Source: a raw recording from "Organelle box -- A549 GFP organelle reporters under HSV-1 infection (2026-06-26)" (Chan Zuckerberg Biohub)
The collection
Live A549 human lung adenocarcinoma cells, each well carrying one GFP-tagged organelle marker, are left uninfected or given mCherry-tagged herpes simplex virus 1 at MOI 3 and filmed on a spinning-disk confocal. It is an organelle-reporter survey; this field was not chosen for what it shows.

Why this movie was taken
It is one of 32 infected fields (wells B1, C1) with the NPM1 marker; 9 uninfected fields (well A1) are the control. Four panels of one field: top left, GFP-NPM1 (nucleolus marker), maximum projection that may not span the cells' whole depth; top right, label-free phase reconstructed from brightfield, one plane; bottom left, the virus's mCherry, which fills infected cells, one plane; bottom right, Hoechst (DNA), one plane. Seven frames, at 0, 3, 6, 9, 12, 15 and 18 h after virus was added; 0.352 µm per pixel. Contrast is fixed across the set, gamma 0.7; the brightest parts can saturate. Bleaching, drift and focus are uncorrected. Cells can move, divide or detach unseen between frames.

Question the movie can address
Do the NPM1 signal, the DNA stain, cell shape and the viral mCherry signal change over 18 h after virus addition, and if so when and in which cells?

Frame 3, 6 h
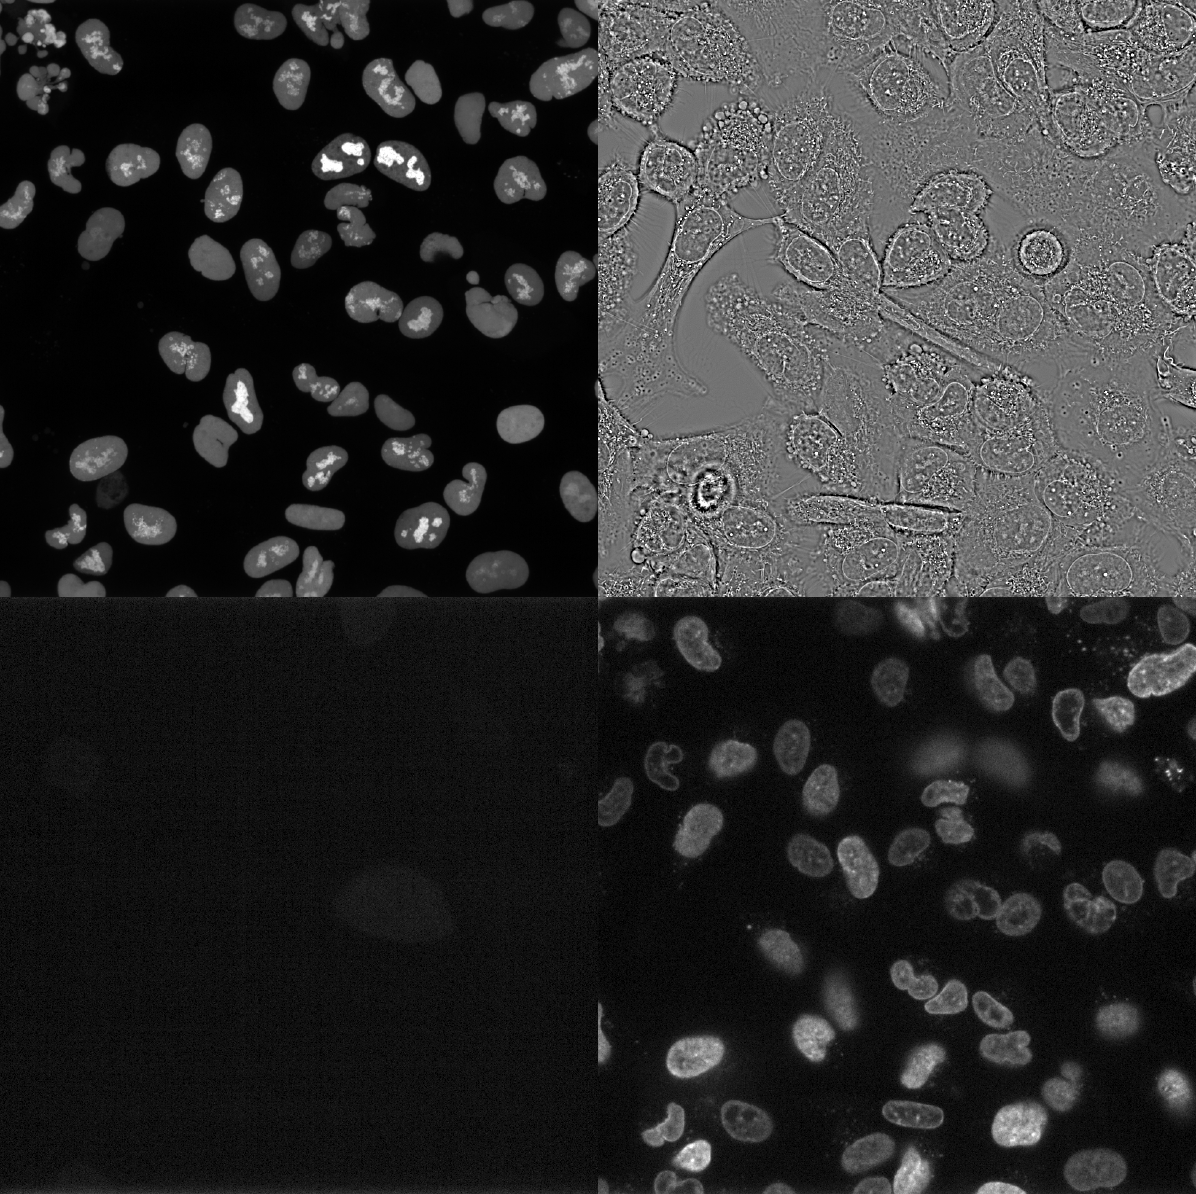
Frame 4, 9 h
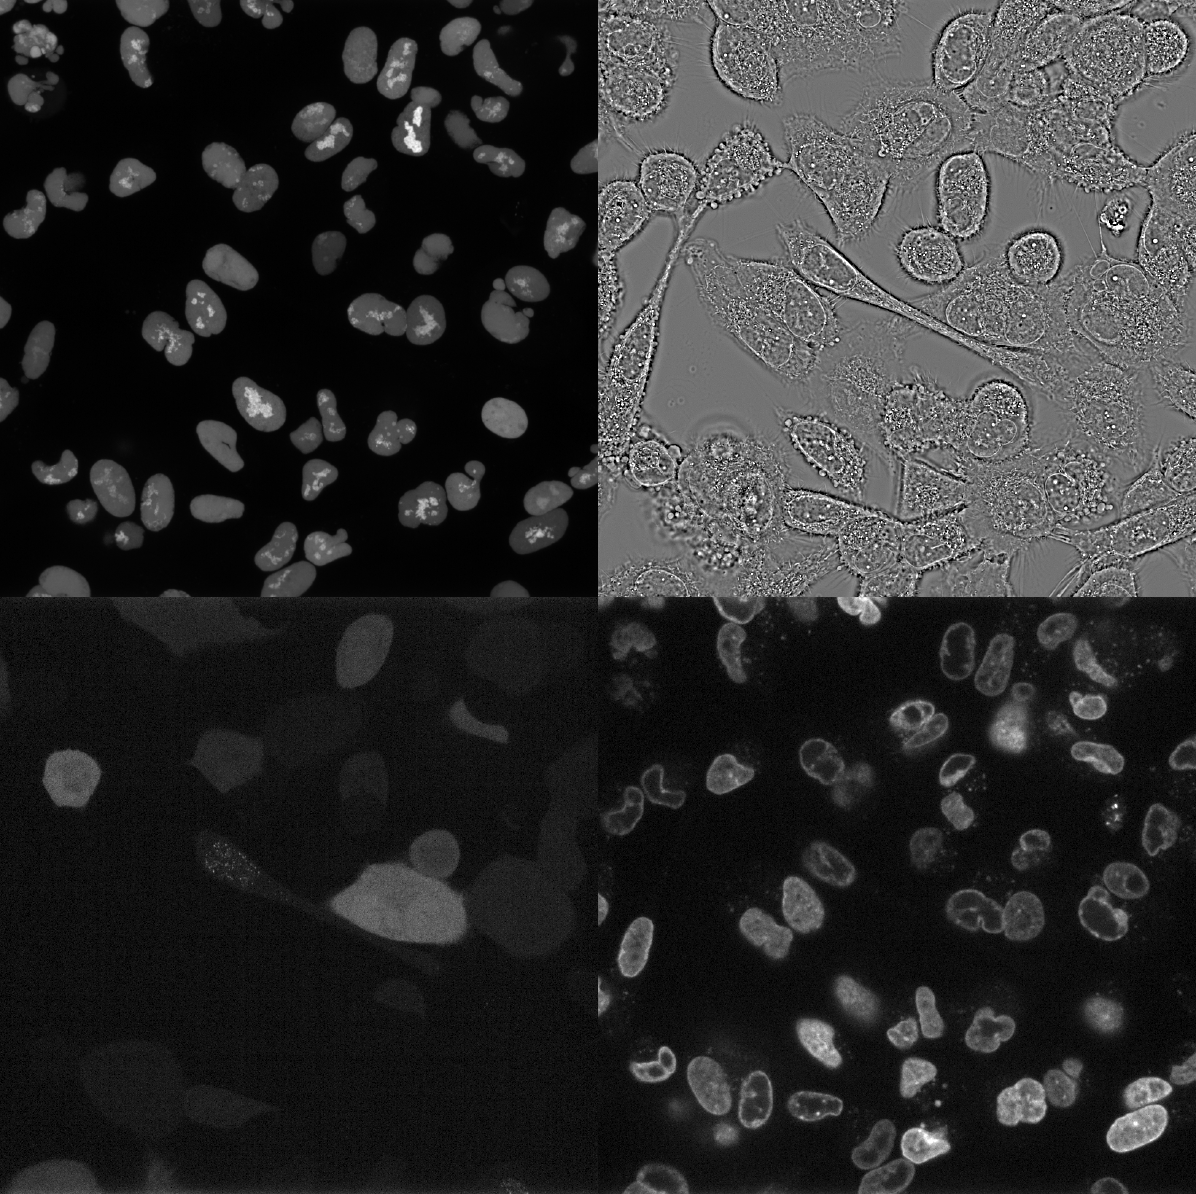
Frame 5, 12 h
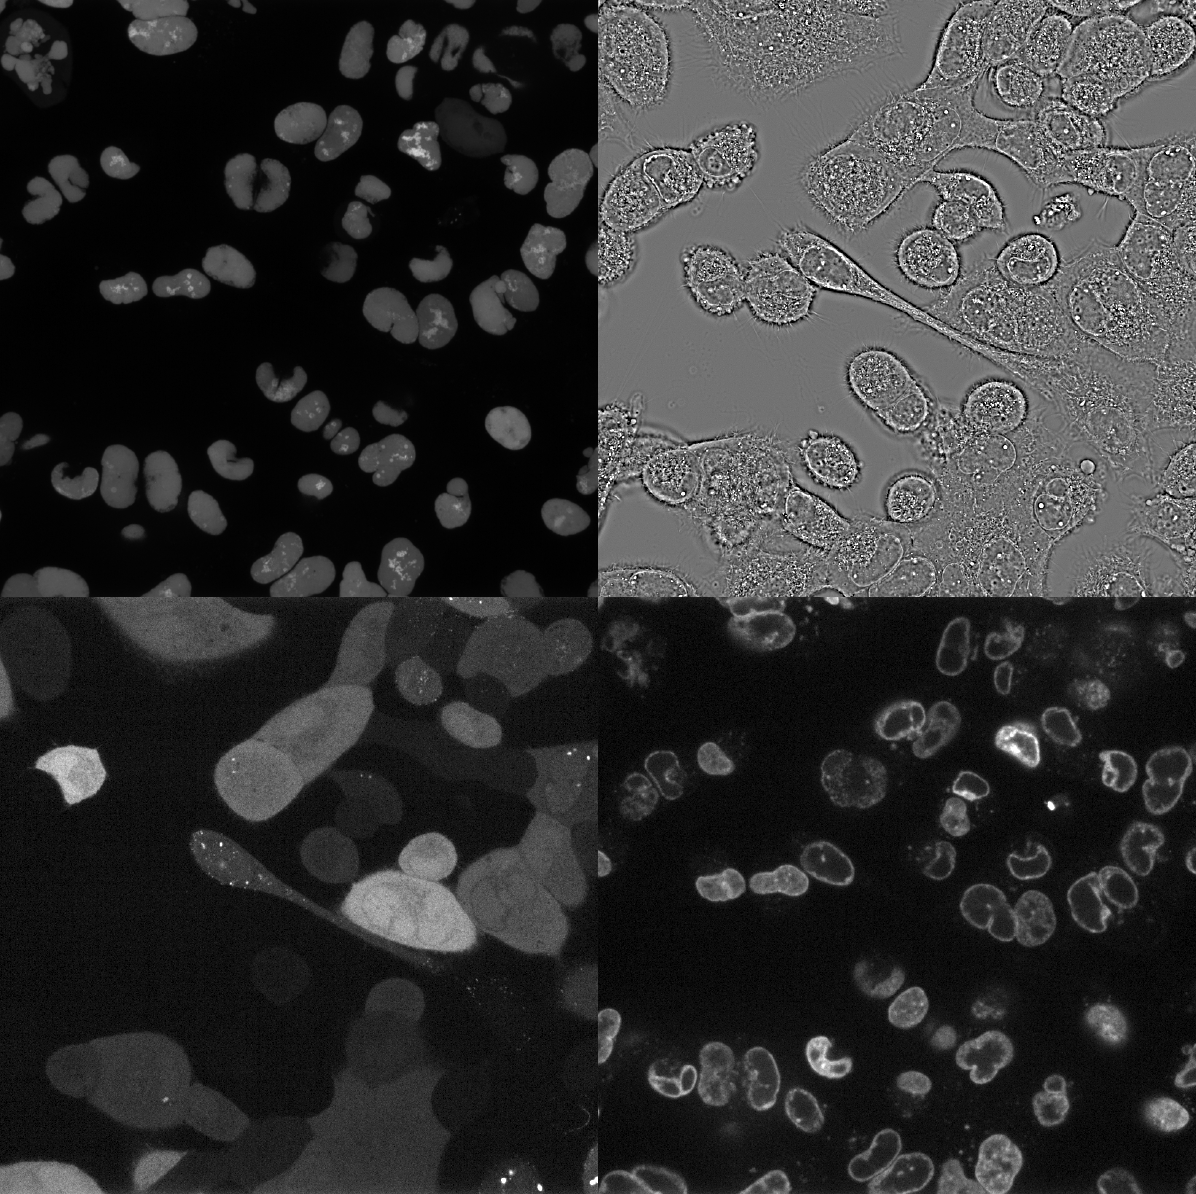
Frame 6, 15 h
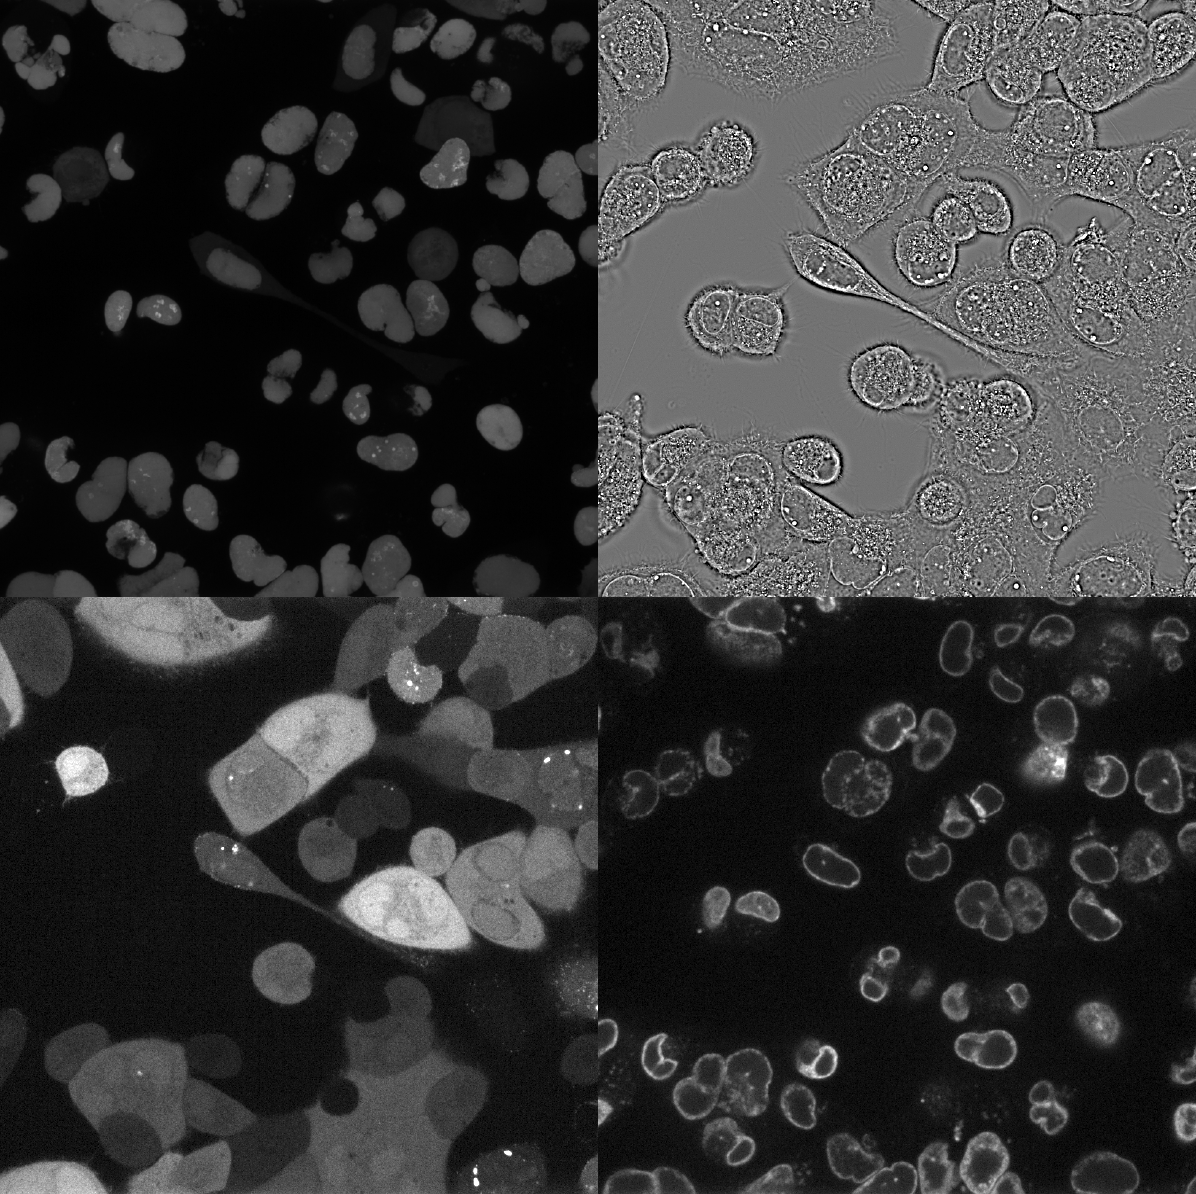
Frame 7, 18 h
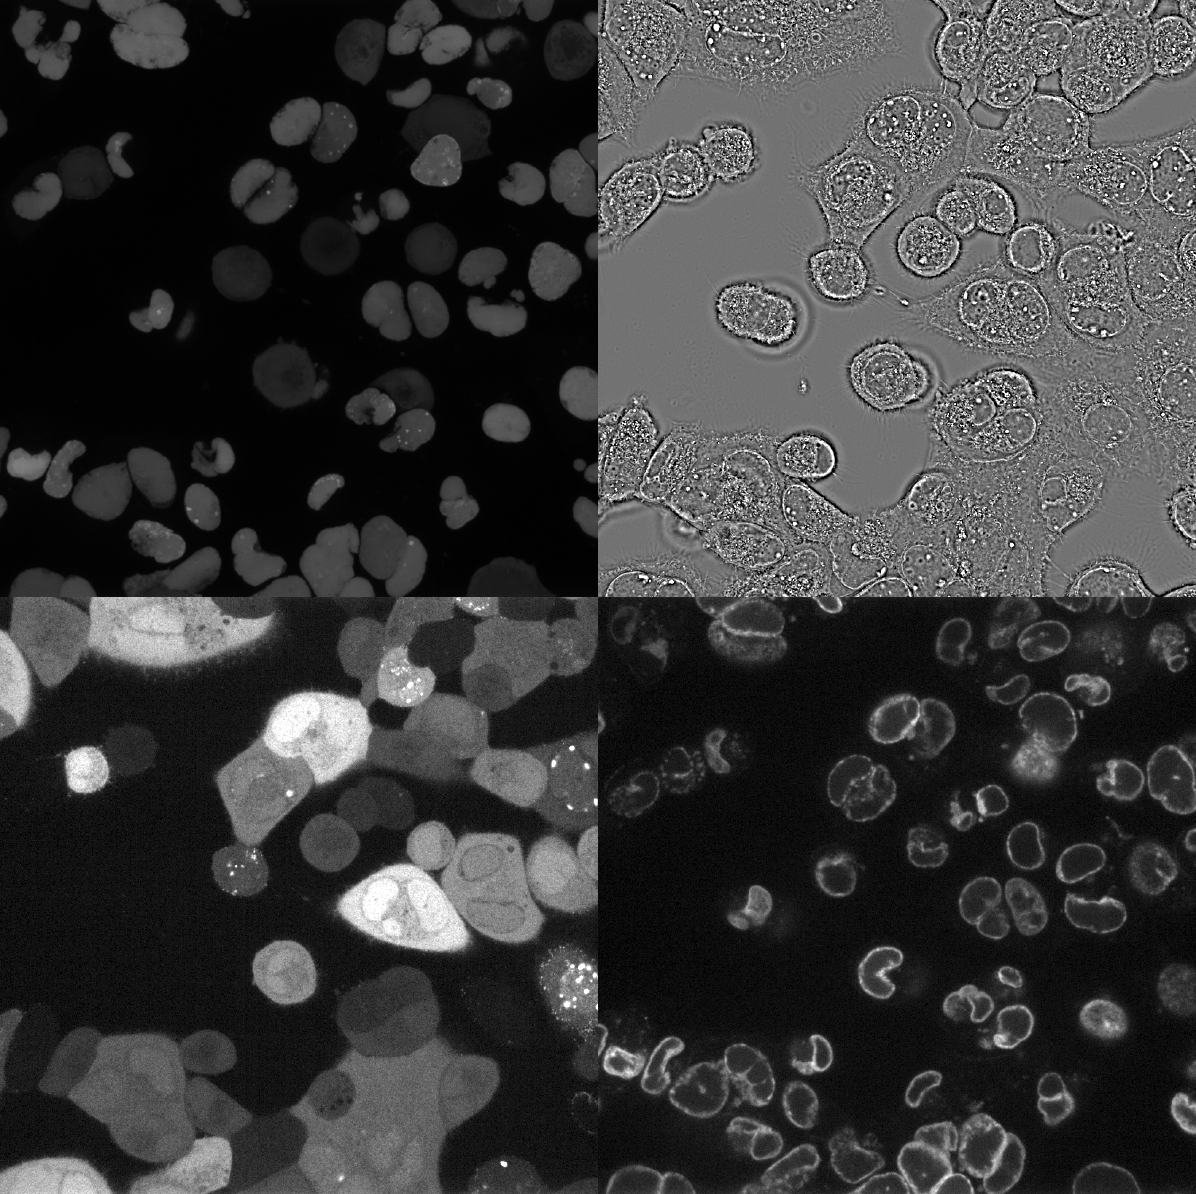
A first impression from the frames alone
Nuclear NPM1 spills through the cell body while the Hoechst rim persists, regardless of reporter level. Seen: NPM1 confined to a notched nucleus in one frame fills the cell body dimly in the next, in one cell at 12 h, more at 15 h and more at 18 h. Ring-shaped DNA and mCherry remain, which argues against mitosis or complete lysis. The modest spindle cell and the very bright edge cell both do it, while the brightest area does not. Established: HSV-1 remodels lamina, pores and envelope. Inference: a late switch in the nuclear barrier or in import, set by something other than the amount of viral reporter. Rounded cells seem over-represented, so rounding, detachment or early death may be the trigger.

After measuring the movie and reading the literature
Nuclear protein floods some herpes-infected cells late
Between 12 and 18 hours after herpes infection, about a quarter of the cells scored in four fields had lost a normally nuclear protein (NPM1) into the whole cell body, usually with the DNA rim and the virus's red fluorescence still in place, but whether the nuclear barrier fails or only this protein's transport changes is untested.

First, what could not be tested. No calls remain, so there is no z-stack, no NLS reporter, no blind scoring and no rounded non-mitotic uninfected cell. The cause therefore stays open.

What is seen: NPM1 normally sits in the nucleolus, and in infected cells it mostly spreads through the nucleus first. Later, in a minority, it fills the whole cell. By 18 h, 27 of 105 marked objects in four infected fields were in that state; 22 distinct cells were followed in four channels. The spindle, bright edge cell and rounded neighbour named by the first reader all do it.

Before the event, GFP just outside the nucleus is 1-2% of that inside, limited by the display floor. Afterwards hand-placed points give ratios of 0.58-1.93 (16 points, 12 cells), with nuclear brightness down to 25-41% within 3 h in seven cells, 54% in G, and over two steps in C and E. Four cells were caught half-way, so the event is not always abrupt. The automatic annulus measure failed after leakage.

A maximum projection can overlay cytoplasm on nucleus and bias ratios. It cannot easily make the outline appear out to a spindle's tips while that nucleus dims and its neighbours do not.

DNA usually stays as a rim, which argues against mitosis, but N and I show no clear ring, H is ambiguous and B and S are beaded. mCherry mostly holds or rises, slips by 7-9% in C and F, and is nearly absent in X. Two uninfected movies show cytoplasmic NPM1 mostly in mitotic or daughter cells; a few edge cells were unclassifiable.

Reporter level: no association was found (mean rank 0.53), but one field leans the other way (p=0.07) and absence of association is not independence. Rounding: 9 of 15 classified cells were spread when first leaked, 6 of 15 round, and one rounded in the same interval; so prior rounding is not required, though it may contribute. Nucleolar spots were gone in 9 of 9 measured cells, weak because the population median is also zero.

Barrier weakening is my first choice (50%), as HSV-1 is reported to dilate pores at 12-16 h (PMC6584977). An NPM1-specific transport or binding change is close (33%): NPM1 shuttles and binds US11, and 7 of 16 ratios exceed 1.1. Early death is 13%.

The record has no paper. Opened papers cover nucleolar dispersal, envelope impairment and a nucleolar protein reaching the cytoplasm. The title most likely to anticipate this, on HSV-1 envelope breakdown, was closed. What is left as new is the live sequence in single cells: a new case of a known kind.

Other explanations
1. NPM1-specific change (import block, more export, or viral or cytoplasmic binding): about 33%. For: NPM1 shuttles and binds HSV-1 US11, partly cytoplasmic; ratios above 1.1 in 7 of 16 points. Against: cell-wide even filling. Not separable here. 
2. Early programmed death opening the nucleus: about 13%. For: rounding during or after leakage in C, E, N, P; beaded DNA in B and S. Against: no pyknosis; leaked A, B, D, Q, T, U are still present in a later frame. No death dye. 
3. Mitosis or mitotic exit: about 3%. It explains most control cases and the condensed-DNA cell Y in B1_15 (excluded); N and I, without a clear ring, are not fully protected from it. 
4. Projection, focus, bleaching: about 1% for the phenomenon as a whole. It can bias ratios, and cytoplasm above or below the nucleus is projected onto it.

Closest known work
Nearest opened: PMC6584977 (passages), HSV-1 in Vero cells: pores dilated up to 400 nm and envelope impairment at 12-16 h, Us3-facilitated. Same virus species and window; fixed cells, capsid-centred, no nuclear protein followed live. 
PMC13228041 (opened, passages): nucleolar GRWD1 goes nucleolus, nucleoplasm, perinuclear cytoplasm from 6 h in HSV-1-infected HeLa. Same order; clusters, fixed, earlier. 
PMC3019417 (opened whole): UL24 drives B23/NPM1 redistribution; covers the nucleolar step only. 
PMC4704560 (opened, passages): NPM1 shuttles, binds US11; cites adenovirus protein V moving B23 to cytoplasm. 
PMC10535440 (opened, passages): cites UL24-dependent B23 dispersal. 
PMC6832731 (opened, passages): chromatin margination; no leakage in passages read. 
PMC4101023 (Maric 2014; could not be opened): title reports HSV-1-induced nuclear envelope breakdown; may already contain the mechanism. 
Left as new: live single-cell sequence of cell-wide NPM1 loss with the DNA rim and mCherry kept, including half-way cells and leakage before rounding in three cells.

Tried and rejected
Hoechst-ring segmentation with N/C threshold missed visible positives and flagged 0-3 objects per frame in infected and control alike: it gives no infected-control difference and fails its positive control. GFP-intensity segmentation rose from 2-6 to 10-25 objects in infected fields from 0 to 18 h (controls 0-10), but mixes dim nuclei and overlaps with leaked cells; not used as a rate. Annulus C/N after leakage is unusable. Two hand points discarded. Some diffuse objects at 9 h were not classified: one in C1_0, and a spiky cell with little Hoechst in B1_15. Faint sheets around clustered bright nuclei in C1_0 at 18 h were not counted. Integrated GFP was not used, as the projection prevents a conservation test.

